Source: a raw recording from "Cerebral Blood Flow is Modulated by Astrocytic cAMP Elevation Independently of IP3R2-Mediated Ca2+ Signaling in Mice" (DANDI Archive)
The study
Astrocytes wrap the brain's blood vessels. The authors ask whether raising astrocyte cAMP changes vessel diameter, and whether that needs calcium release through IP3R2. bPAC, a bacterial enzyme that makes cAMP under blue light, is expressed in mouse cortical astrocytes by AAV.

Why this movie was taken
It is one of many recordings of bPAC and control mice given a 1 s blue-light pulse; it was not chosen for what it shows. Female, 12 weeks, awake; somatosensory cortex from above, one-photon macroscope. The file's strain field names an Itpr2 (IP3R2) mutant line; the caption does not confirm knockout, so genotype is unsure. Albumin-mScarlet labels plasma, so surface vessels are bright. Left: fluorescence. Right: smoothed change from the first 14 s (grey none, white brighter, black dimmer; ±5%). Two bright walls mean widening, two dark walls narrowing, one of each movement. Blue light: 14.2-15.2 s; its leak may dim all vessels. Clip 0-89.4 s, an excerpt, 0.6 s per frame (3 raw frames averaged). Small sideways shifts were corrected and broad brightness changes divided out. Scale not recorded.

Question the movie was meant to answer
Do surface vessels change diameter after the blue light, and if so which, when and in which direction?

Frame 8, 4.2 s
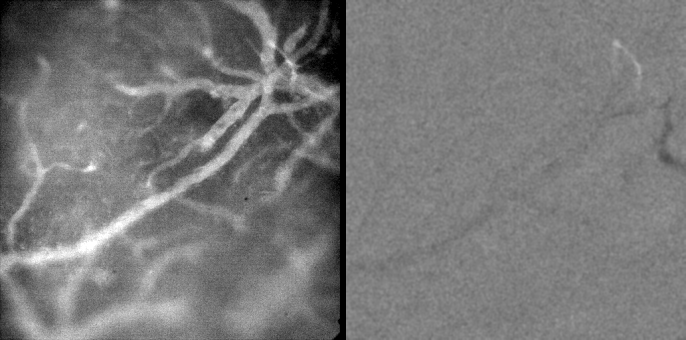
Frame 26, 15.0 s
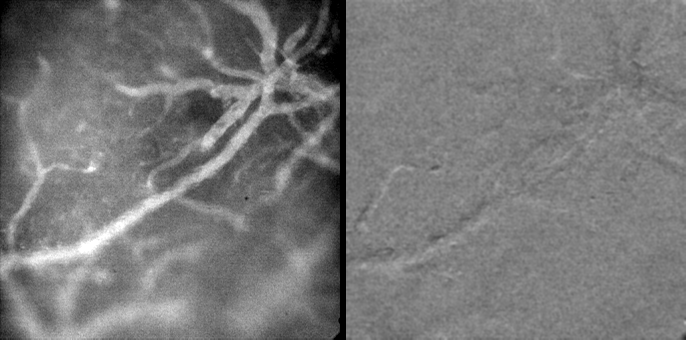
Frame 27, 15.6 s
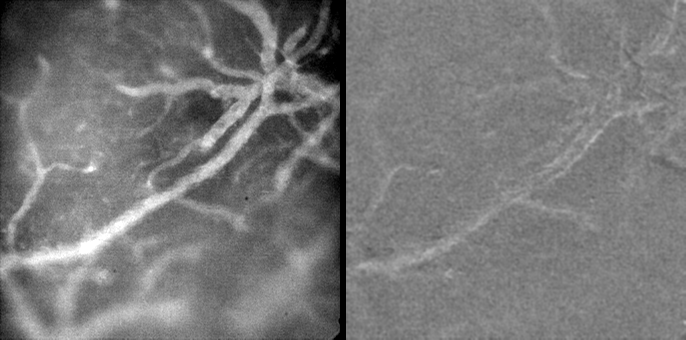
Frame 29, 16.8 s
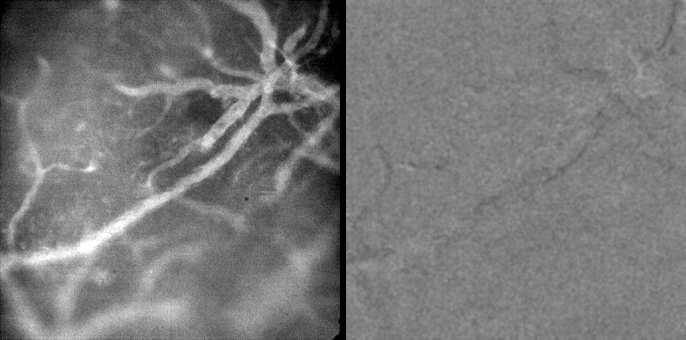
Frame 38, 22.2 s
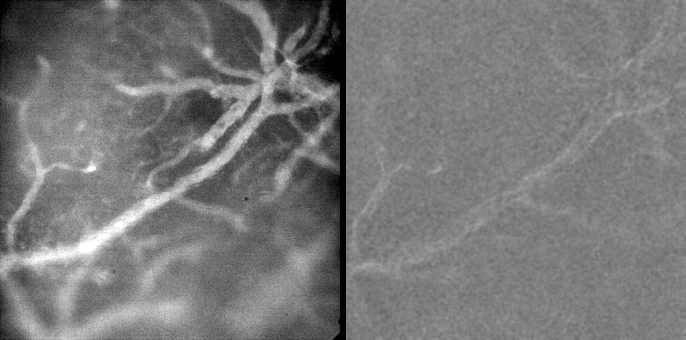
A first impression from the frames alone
The thin vessel and the kinked path may form one channel carrying alternating red-cell-rich and plasma-rich stretches. Seen: at 4.2 s the thin vessel is bright while both arms of the kinked path are dark. At 4.8 s the bright signal runs on through the hub into the upper arm, and only the lower arm stays dark. At 20.4 s the thin vessel and hub are bright and the lower arm is dark. At 86.4-87.0 s the whole kinked path is dark, and by 89.4 s darkness remains mainly in the lower arm. The dark stretch thus clears from the hub outward in at least two episodes. Known: albumin labels plasma and red cells exclude it. Inference: a packed red-cell stretch moves away from the hub, followed by plasma-rich blood. The last clearance takes about 3 s and the first under about 1 s, so flow probably slows at the end. The notes treated the two vessels as separate, opposite signals. One episode precedes the light, so bPAC is not required.

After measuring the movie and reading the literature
Neighbouring small vessels brighten and darken in opposition
In an awake mouse, each clear darkening of a kinked surface vessel came with a brightening of a thin vessel across a shared hub, and the darkness cleared outward from the hub; what moves inside, and whether the two vessels are joined, was not tested.

What is untested comes first: no red cells were labelled, depth and flow direction are unknown, the vessels were not shown to join, and no behaviour record was available. The cause and mechanism below are inferred.

The brightness change itself is real. A thin vessel entering a vascular hub brightens while a kinked path beyond it darkens. Of six clear lower-arm dips, six have a thin-vessel peak within one frame, against 1.4 by chance, and a longer seventh ends the clip. The first precedes the light. The converse is weaker: six of eleven thin-vessel peaks have a clear dip. The opposition (r = -0.74) remains at -0.67 after arterial signals are removed.

Could processing have made it? Each frame averages three raw frames, which can merge fast movement into apparent simultaneity; that limits the timing claims but cannot make opposite signs. Dividing out broad brightness could give faint tissue changes, but those stay much smaller than the vessel changes. Event-frame shifts are below 0.2 pixel, with slight focus dips at frames 8, 34 and 146. One-photon projection cannot separate fewer plasma molecules from a vein flattened in depth. The excerpt cuts off the final event.

The lower arm loses contrast without losing fitted width, unlike a narrowing arterial branch. This favours a change in filling, but a blurred vessel could mislead the fit.

The single-channel idea is partly supported. The lower arm recovers after the upper arm in six of six dips by 0.1-0.6 s, while control lines on arteries have no consistent order. A bright line also runs into the upper arm at frame 9. Against it, the thin vessel and hub do not darken before the arms, and the lagged correlation never turns clearly positive. The last dark episode does not clear within 3 s.

Arterial narrowing accompanies four of six dips, but only four of twelve narrowings have one, so it is not a sufficient trigger.

Similar switching is clear in three of five other movies, including control 391, where a dark kinked vessel meets a bright one at a sharp boundary. Opposite-phase partners were found in two of five. bPAC is therefore not needed.

The nearest opened work shows opposite haematocrit changes in artificial networks (PMC7571285). What may be new is spontaneous switching in awake surface vessels. Venous compression, known for dural and meningeal vessels in locomotion, remains a serious rival. The source paper was not found. Unaveraged frames, labelled red cells and a movement record would decide it.

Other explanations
1. Flattening of a superficial vein (dural or pial) in a movement or pressure event, with the thin vessel filling in compensation. For: whole-lumen dimming at unchanged projected width; this lab's related preparation thins the skull until dural vessels are visible; dural vessels constrict and meningeal veins lose blood volume in locomotion. Against: pial arteries dilate in locomotion, while here they are unchanged or narrower; ordered clearing; in 391 and 364 the same vessel goes both brighter and darker. About 27%.
2. The first reader's single channel with alternating stretches. For: continuous bright line at frame 9; outward clearing 6 of 6; bright transients reach the outer hub later in 6 of 7 by endpoints. Against: thin vessel and hub do not darken before the arms; thin-to-later-lower correlation never exceeds +0.19. Transit faster than 0.6 s could hide it. About 13%.
3. Motion, focus or flat-field artefact. Against: sub-pixel shifts, small tissue change. For: focus dips slightly at frames 8, 34 and 146. About 8%.
4. bPAC or blue light. Against: frame 8 precedes the light and control 391 shows similar switching. Very unlikely.

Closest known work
PMC7571285 (passages opened), nearest: in artificial networks red cells generally enter the high-flow branch, and dilating one channel raises haematocrit in some channels and lowers it in others. Same: opposite changes in connected vessels. Differs: in vitro, low haematocrit, imposed dilation. Left as new, if the inference holds: spontaneous, repeated switching in awake cortical surface vessels.
PMC11931294 (passages opened): early blood-volume fall in draining and meningeal veins at locomotion. Differs: haemoglobin, tied to running, no opposite-phase neighbour in passages read.
PMC4181491 (opened): most dural vessels constrict in locomotion while pial vessels dilate. Differs: diameter.
PMC10487464 (passages opened): same label and thinned-skull macroscopy; arteriole diameter only.
PMC4552763 (not opened, abstract): simulated cell/plasma separation at bifurcations.
PMC12340613 (not opened, abstract): capillary stalls and oxygen.

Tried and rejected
Kymograph at 0.6 s: blocks of opposite sign meeting near one point, slope mainly in recovery; raw 0.2 s frames were not available. Shifts and focus as the cause: too small, slight dips noted. The Gaussian fit on the trunk failed; the branch served as positive control. Arterial narrowing as sufficient driver: narrowed after counting 4 of 12. Trunk clearing-order control is noisy because the trunk has no clear dips. Dark-cluster count across movies discarded for baseline drift. Automatic traces show transient dark spots in 5 of 5 movies but do not separate lumen from wall changes, so they are not counted. First registration script failed.

